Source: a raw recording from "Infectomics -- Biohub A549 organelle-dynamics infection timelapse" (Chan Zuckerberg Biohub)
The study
Live A549 human lung adenocarcinoma cells carrying a fluorescent organelle reporter are filmed in 3D on Mantis, a combined label-free and light-sheet microscope, either uninfected or infected with Zika or Dengue virus. With this marker, the record lists uninfected and Dengue (MOI 5) fields.

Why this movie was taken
It is one of 12 uninfected control fields (wells B1 and B4; no virus or vehicle added), collected for comparison with infected wells. It was not chosen for any event and may be uneventful. Top panel: fluorescence, green = TOMM20 (mitochondria). A viral sensor (magenta) is listed, but this well shows only background in that channel, so its cells appear to lack it. Bottom panel: label-free phase of the same field, one plane. 0.189 µm per pixel; 50 frames, 28 min apart, from 4.5 to 27.37 h after the plate's other wells were infected (taking the archive's 'hours post perturbation' as the first frame). Fluorescence is a projection that may not span the whole cell depth, shown at gamma 0.7 and fixed contrast; the brightest parts can saturate. Bleaching, drift and focus are not corrected. Fields of one well may overlap.

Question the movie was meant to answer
Without virus, how do the cells and their mitochondria look and behave over about 23 h, as a baseline for infected wells?

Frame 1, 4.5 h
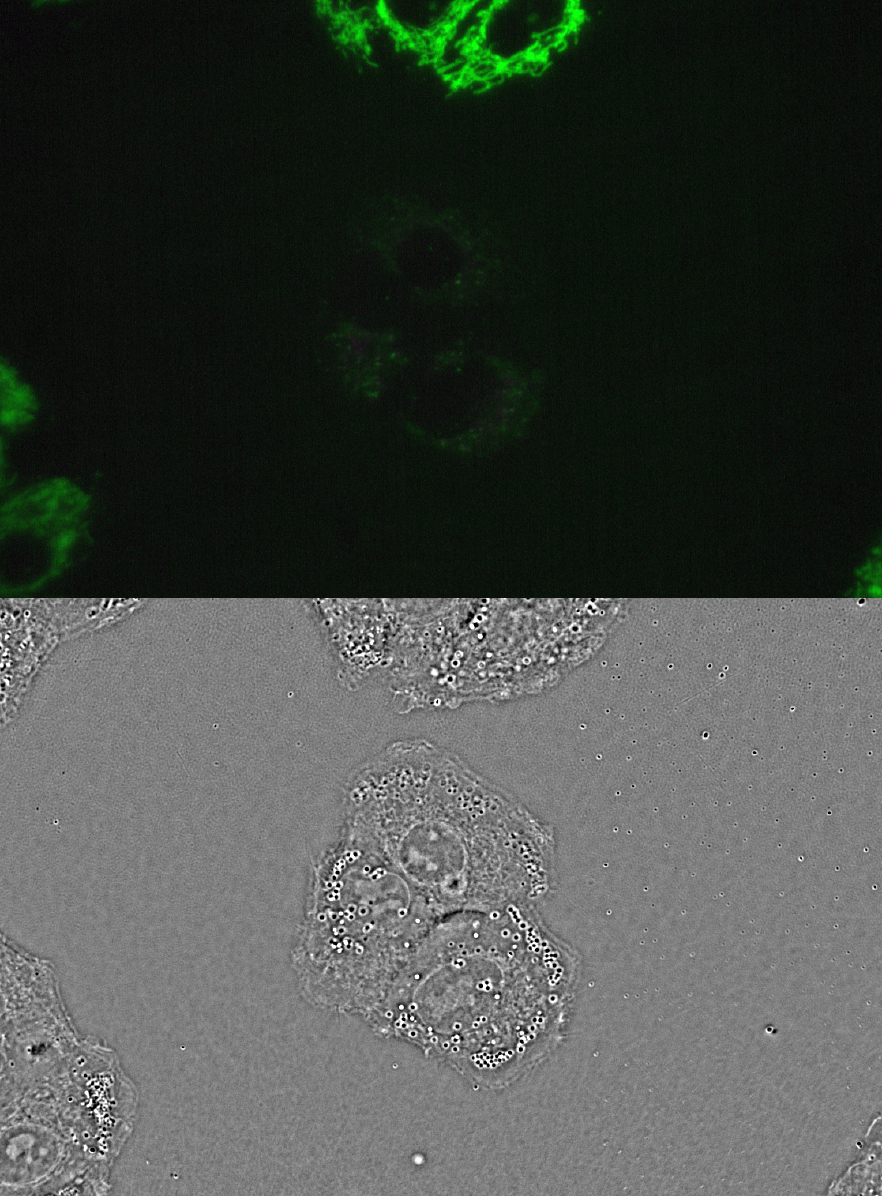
These A549 cells are alveolar-type epithelial cancer cells that adhere, spread, crawl and divide as small islands. TOMM20 is a receptor of the translocase in the mitochondrial outer membrane, where it recognises proteins made in the cytosol for import, so the reporter outlines mitochondria but does not measure their respiration. In healthy cells mitochondria fuse, divide and travel along microtubules. Dengue is known from other work to remodel mitochondria and lipid stores, and this uninfected field shows how much both vary without virus.

The cells look spread and in interphase. In the central trio, flat cells with thin, ruffled margins press against one another, each with an intact nucleus, and nucleoli are clear in at least the upper one. Refractile round granules crowd their cytoplasm, probably lipid droplets, perhaps with lamellar bodies or other vesicles. Bare substrate around the islands leaves room to migrate and divide.

Reporter level differs sharply between cells. The upper neighbours carry dense, branched mitochondrial filaments around dark nuclei, whereas the trio shows only faint perinuclear specks. The trio surely has mitochondria; as the three are adjacent and equally dim, they may be sisters descended from a low-expressing or silenced cell, and some of their specks could be autofluorescence. Their mitochondrial shape therefore cannot be judged yet.

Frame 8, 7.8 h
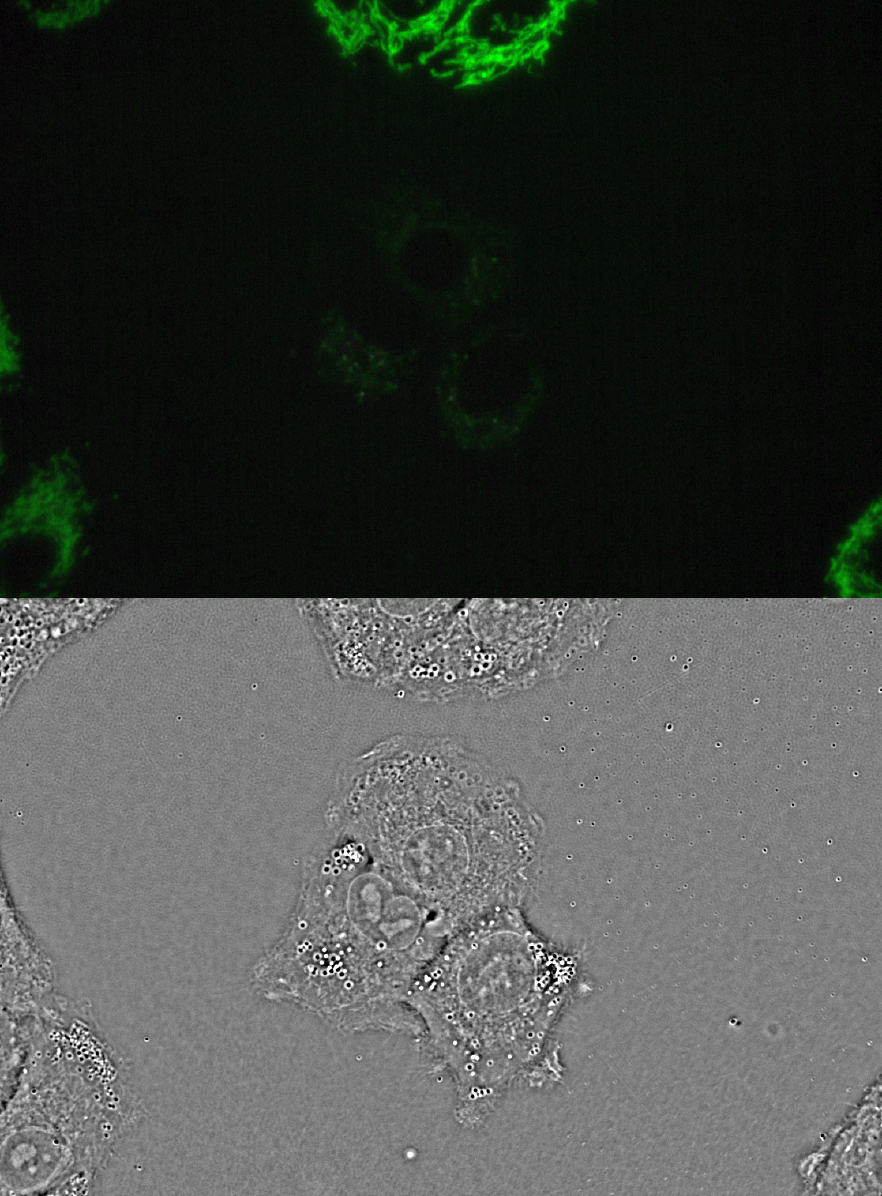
The trio is reshaping its free edges while staying joined, the crawling behaviour expected of healthy A549 cells. The lower cell gives up its smooth, rounded margin first. From about 5.4 h it throws up ruffles, then narrows to an angular body with concave sides between remaining points of attachment. This probably reflects actomyosin pulling in the edge where adhesions release, while actin polymerisation drives the surviving protrusions. Its granules gather at the flanks, most densely on the outer side, as its footprint shrinks. By 7.8 h the left cell spreads a pointed lamella outward, away from its sisters.

That left cell now shows two abutting nuclear outlines, each with a nucleolus. From 5.0 to 7.3 h the same nucleus was a single elongated oval holding two nucleoli, and no cell rounded up or divided, so it is probably one lobed or folded nucleus turning in the focal plane.

The upper neighbours keep long mitochondrial filaments, and the lower-left cell's become easier to resolve, perhaps through focus. The trio stays dim, supporting stable differences in reporter expression.

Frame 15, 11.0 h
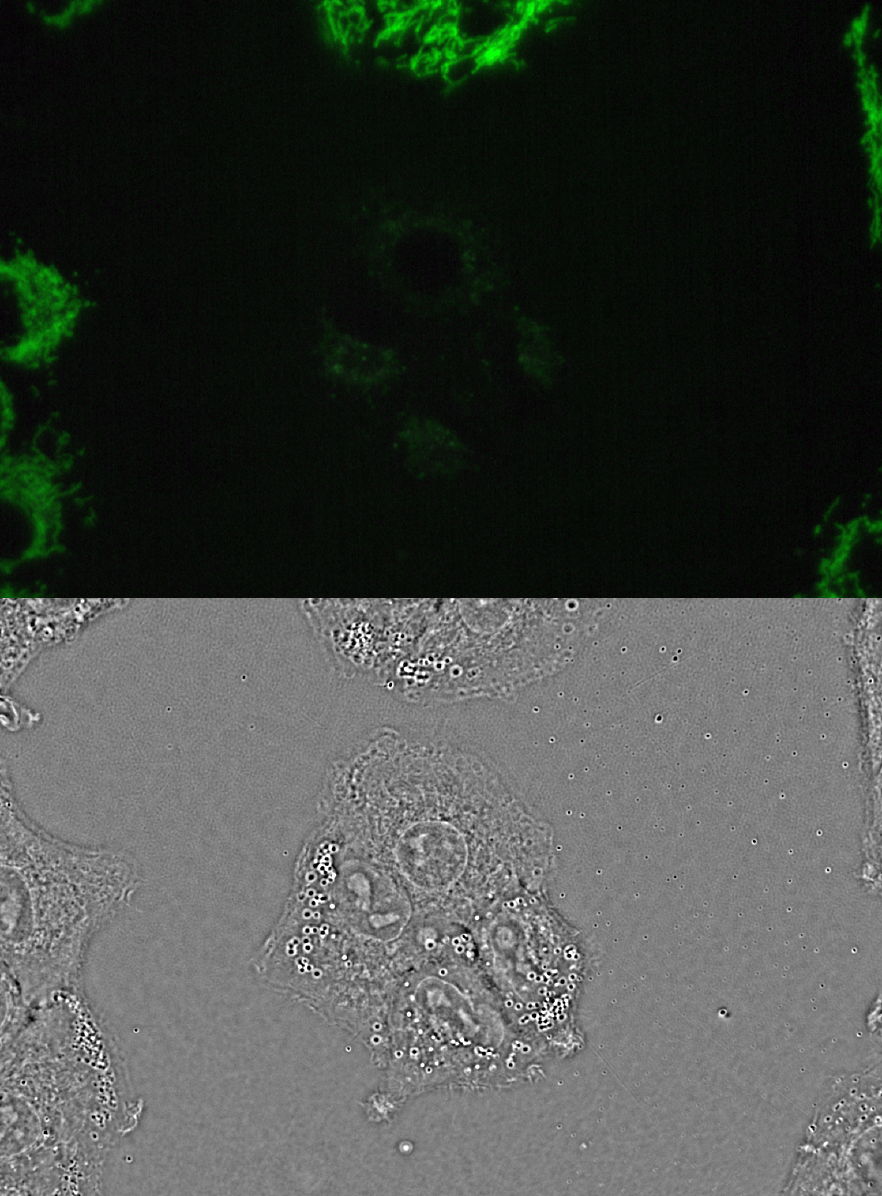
The lower cell of the trio divides, so the island becomes four cells. It draws in its edges at 8.2 h and is a compact sphere by 8.7 h. By 9.2 h a cleft separates two daughters, so anaphase and furrow closure fell mostly between frames. In other cells, mitotic rounding comes from cortical actomyosin tension and osmotic pressure as adhesions loosen, making room for the spindle. Its earlier narrowing, which I read as ordinary edge retraction, was probably at least partly preparation for this.

By 10.1 h both daughters are flattening again with re-formed nuclei, and by 11.0 h each shows irregular nucleoli, as expected in early G1. Both received granules and stay as dim as their mother, supporting inherited low reporter expression.

The left cell's two nuclear outlines now look like one oval, favouring a lobed nucleus over binucleation. At the left, a neighbour extends a broad lamella into open substrate, and its mitochondria move forward behind that front.

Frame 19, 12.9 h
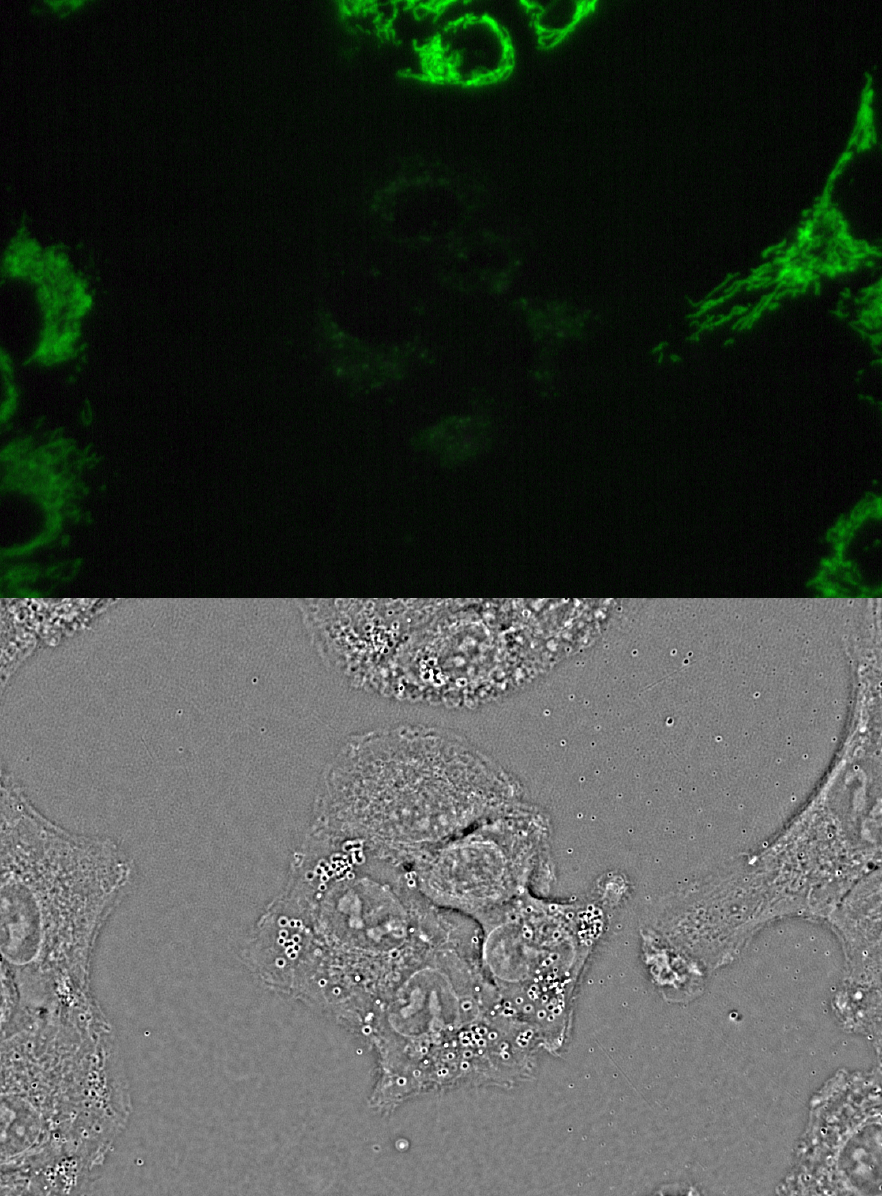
Two neighbouring cells divide in the same interval, one dim and one bright. The island's upper cell is still flat at 11.5 h but a sphere by 12.0 h, tethered toward open substrate by fine retraction fibres. By 12.4 h two daughters lie side by side, so the island has five cells and furrowing again fell between frames. The outer daughter spreads quickly over the mother's old footprint, and in other cells retraction fibres guide such respreading. The inner one, hemmed in by neighbours, is still compact at 12.9 h, with its nucleus re-formed. Both remain reporter-dim. Division about 3 h after the lower cell's would fit sisters with similar cycle lengths but does not prove it.

One bright upper neighbour draws in at 11.5 h and is rounded at 12.0 h, its branched TOMM20 filaments replaced by short, separate rods. By 12.4 h two compact bodies meet at a cleft, and by 12.9 h mitochondria ring the nucleus of each. Both daughters thus inherit mitochondria, and the change fits the fission and later refusion known from mitosis in other cells [PMC8595210].

Meanwhile another bright neighbour drives a broad protrusion toward the island. Its mitochondria enter as long, nearly parallel filaments with a few short pieces near the front, probably carried along microtubules. The nearest island cell extends a small knob toward it, without clear contact yet.

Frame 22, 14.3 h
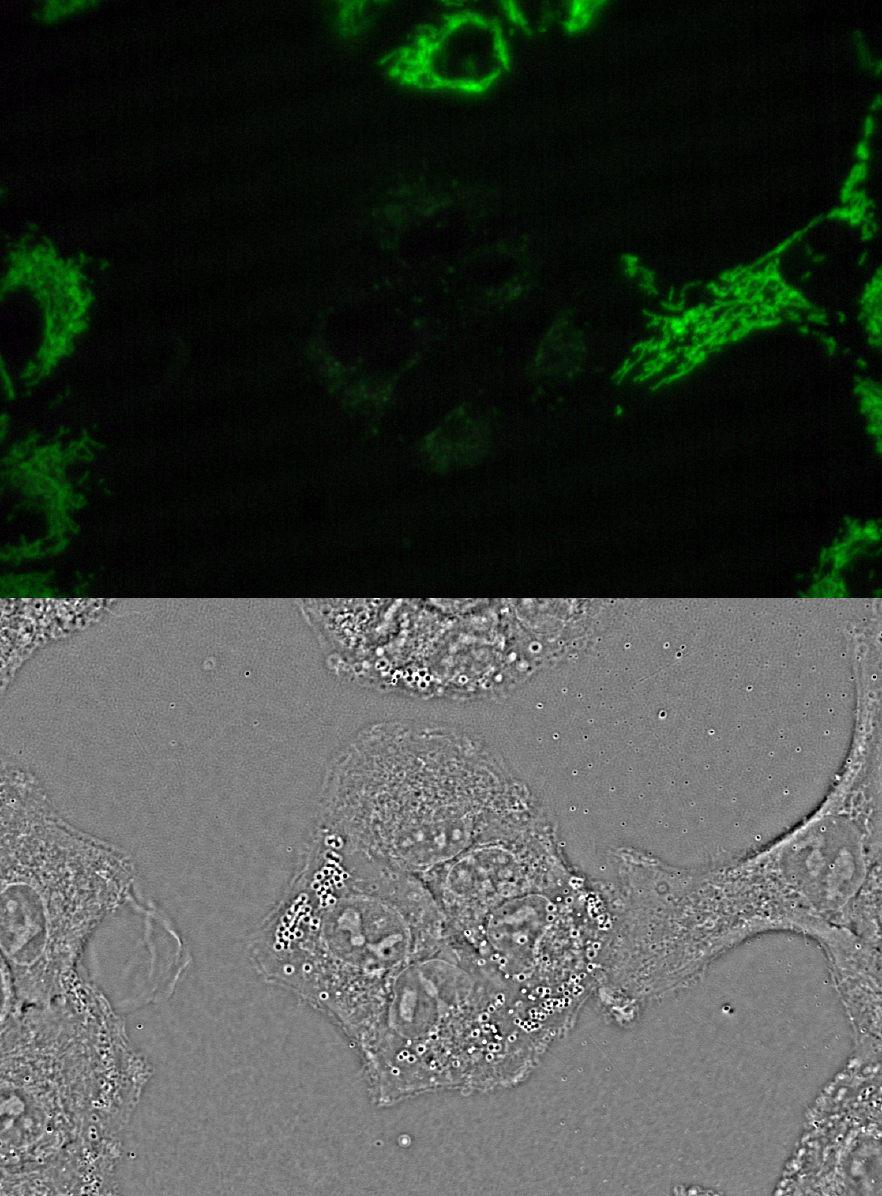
The bright neighbour meets the island and then broadens against it. Its narrow protrusion comes close to the island's flank by 13.4 h and appears to touch it by 13.8 h, while the facing island cell's knob is absorbed into a spreading edge. By 14.3 h the front has widened along the flank, with no obvious overlap. Contact probably slows protrusion where the cells meet, so actin-driven spreading shifts sideways; whether cadherin junctions form cannot be seen.

The mitochondria follow this reshaping: a tight, parallel bundle at 13.8 h fans out by 14.3 h, and a second group enters the front's upper corner. They probably follow redistributed microtubule tracks, and most remain elongated.

Within the island, the compact inner daughter flattens by 13.4 h and shows several nucleoli by 14.3 h. The gaps left around it and its neighbours largely close, restoring the sheet.

A left neighbour gains a thin, folded, rounded veil by 14.3 h, lacking resolved mitochondria. It may be a fresh lamella or a large bleb.

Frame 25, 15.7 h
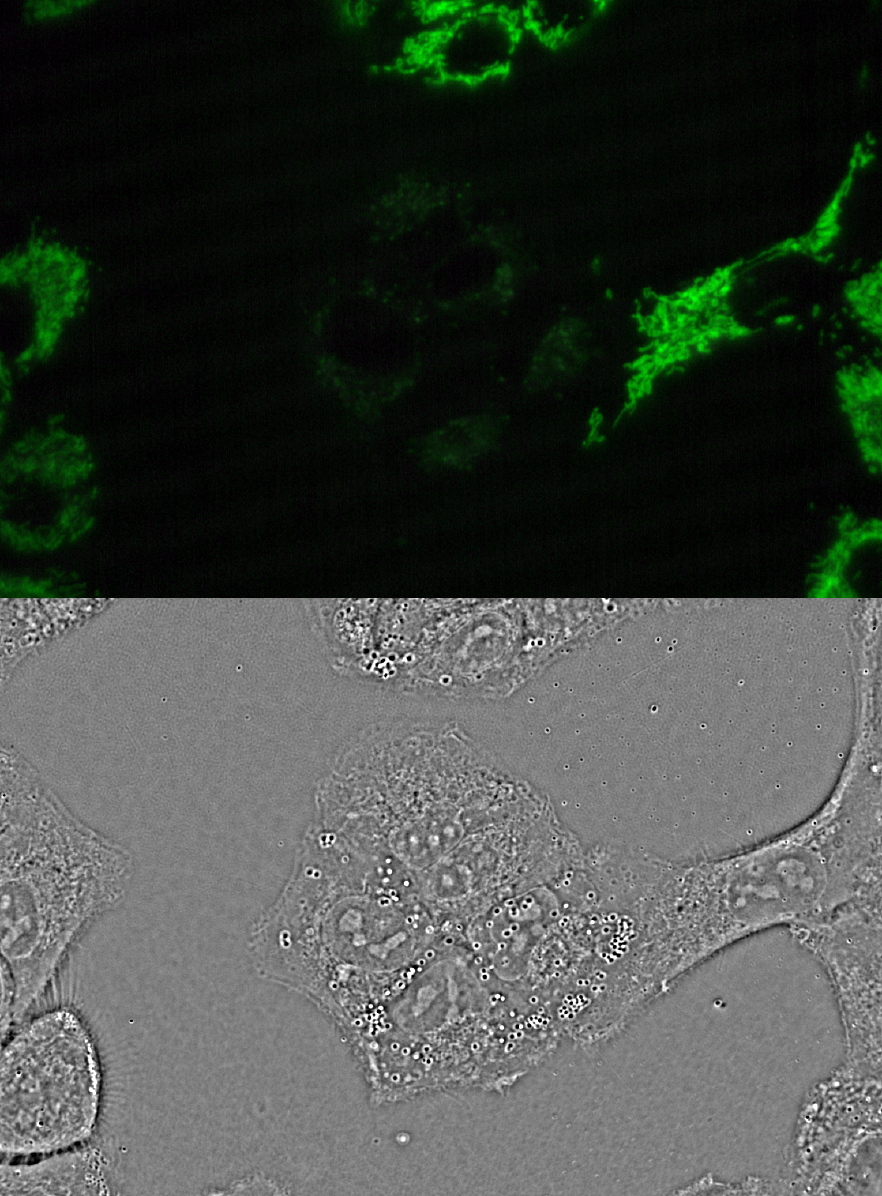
The bright neighbour is advancing into its contact with the island. Its nucleus has moved toward the island behind the widened front, and the boundary is now hard to trace in phase, so close apposition or slight overlap is possible. Its mitochondria keep adjusting: at 14.8 h a parallel bundle reaches along the front's lower edge, by 15.2 h only short pieces remain there, and at 15.7 h most form a dense network with a small outlying cluster. Transport and fission could both contribute.

In the island's left cell, granules leave the outer flank and gather toward the inner and lower borders by 15.7 h. This probably reflects motor-driven transport along microtubules, and suggests the droplets are mobile rather than fixed stores.

A lower-left cell, still flat at 15.2 h, has rounded by 15.7 h, leaving radial retraction fibres. It is probably entering mitosis, although no chromosomes are resolved and its mitochondria still surround a dark centre. The left neighbour's veil vanished by 14.8 h, so it was a transient ruffle or bleb rather than a lasting lamella.

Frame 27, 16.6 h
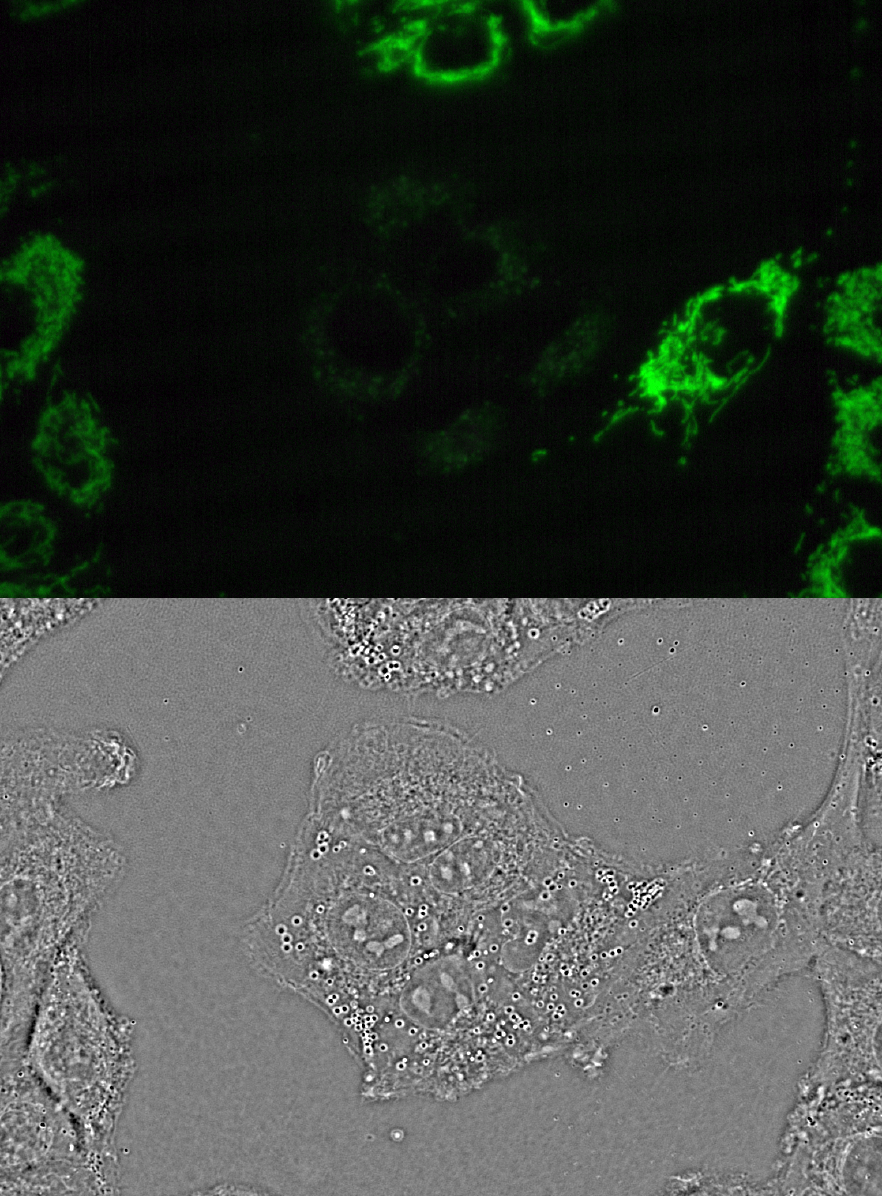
The lower-left cell completes division, confirming that its rounding was mitotic. By 16.2 h it is two compact daughters, so anaphase and furrowing again fell between frames, and by 16.6 h both have flattened. Each inherited TOMM20-labelled mitochondria: packed tightly in the clearer daughter at 16.2 h, they form a looser filamentous ring around a dark centre by 16.6 h. This probably reflects respreading and a rebuilt interphase microtubule array. As in the bright upper neighbour's division, and unlike the dim island ones, mitochondrial inheritance is seen directly.

The bright neighbour moves its cell body toward the island. Its nucleus advances, and most mitochondria leave its rear process, where only scattered pieces remain. At 16.2 h a ruffle rises at its lower edge beside the island; by 16.6 h a thin lamella spreads there, and long mitochondrial filaments fan toward it. Actin probably opens this space before microtubule motors supply mitochondria.

At the left, what appears to be a separate cell, above the neighbour that made the veil, extends a lobe with a ruffled tip. Its own few mitochondria stay well behind that tip.

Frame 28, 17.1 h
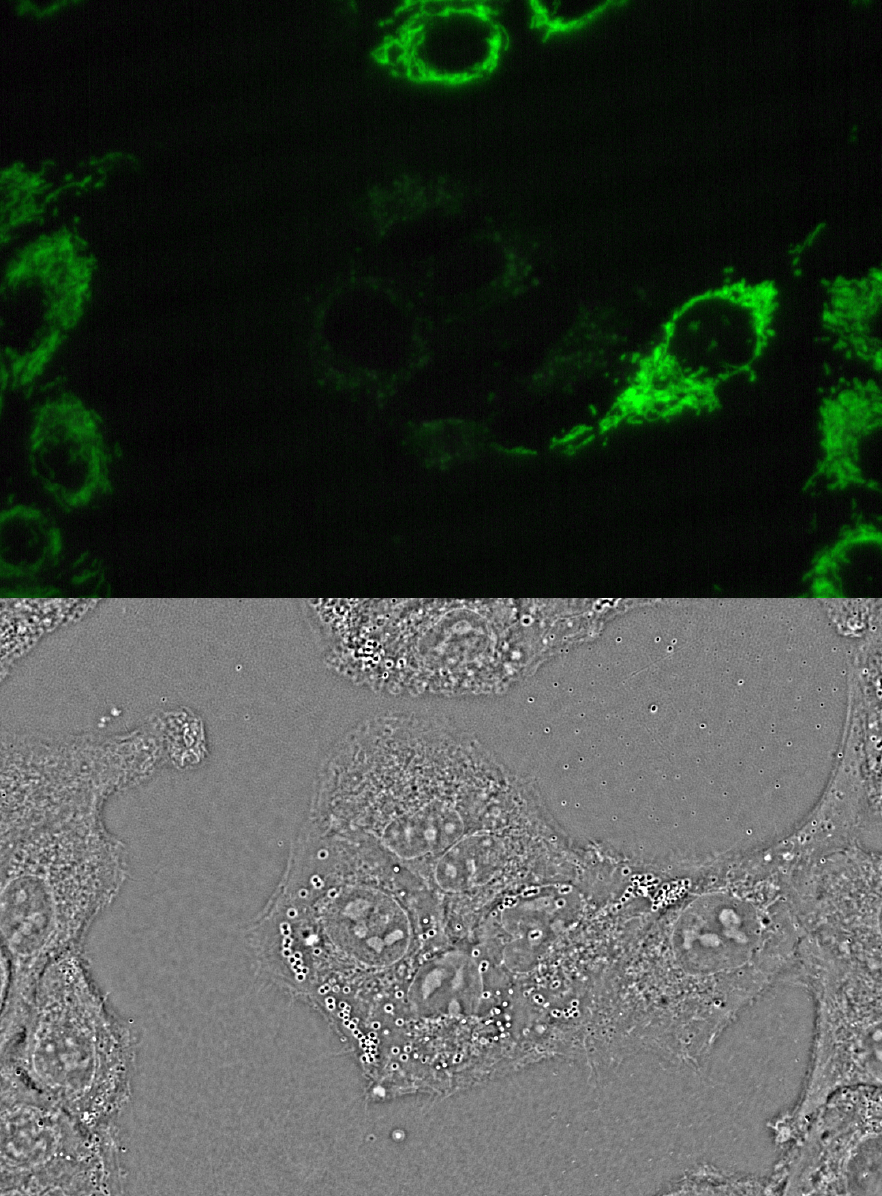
The bright neighbour is pushing mitochondria along the island's lower flank. The fan that reached into its lower lamella at 16.6 h has drawn together, although the lamella persists, so that supply was transient. The organelles now taper into a file of mostly elongated pieces ending within or beside the dim lower island cell. Because the island cells barely express the reporter, these bright mitochondria mark the neighbour's cytoplasm and strengthen the case for slight overlap, with a thin process probably running under or over the island. Transfer between cells cannot be excluded, but the aligned file makes a process likelier.

The upper-left cell's lobe lengthens by roughly 13 µm within one frame, with a ruffled tip and narrower neck. A strand of mitochondria enters its base but not the tip, again fitting actin-led extension followed by microtubule transport.

In the island, the left cell's granules line its outer and lower borders again, so their earlier inward shift was reversible, though focus may affect how many appear.

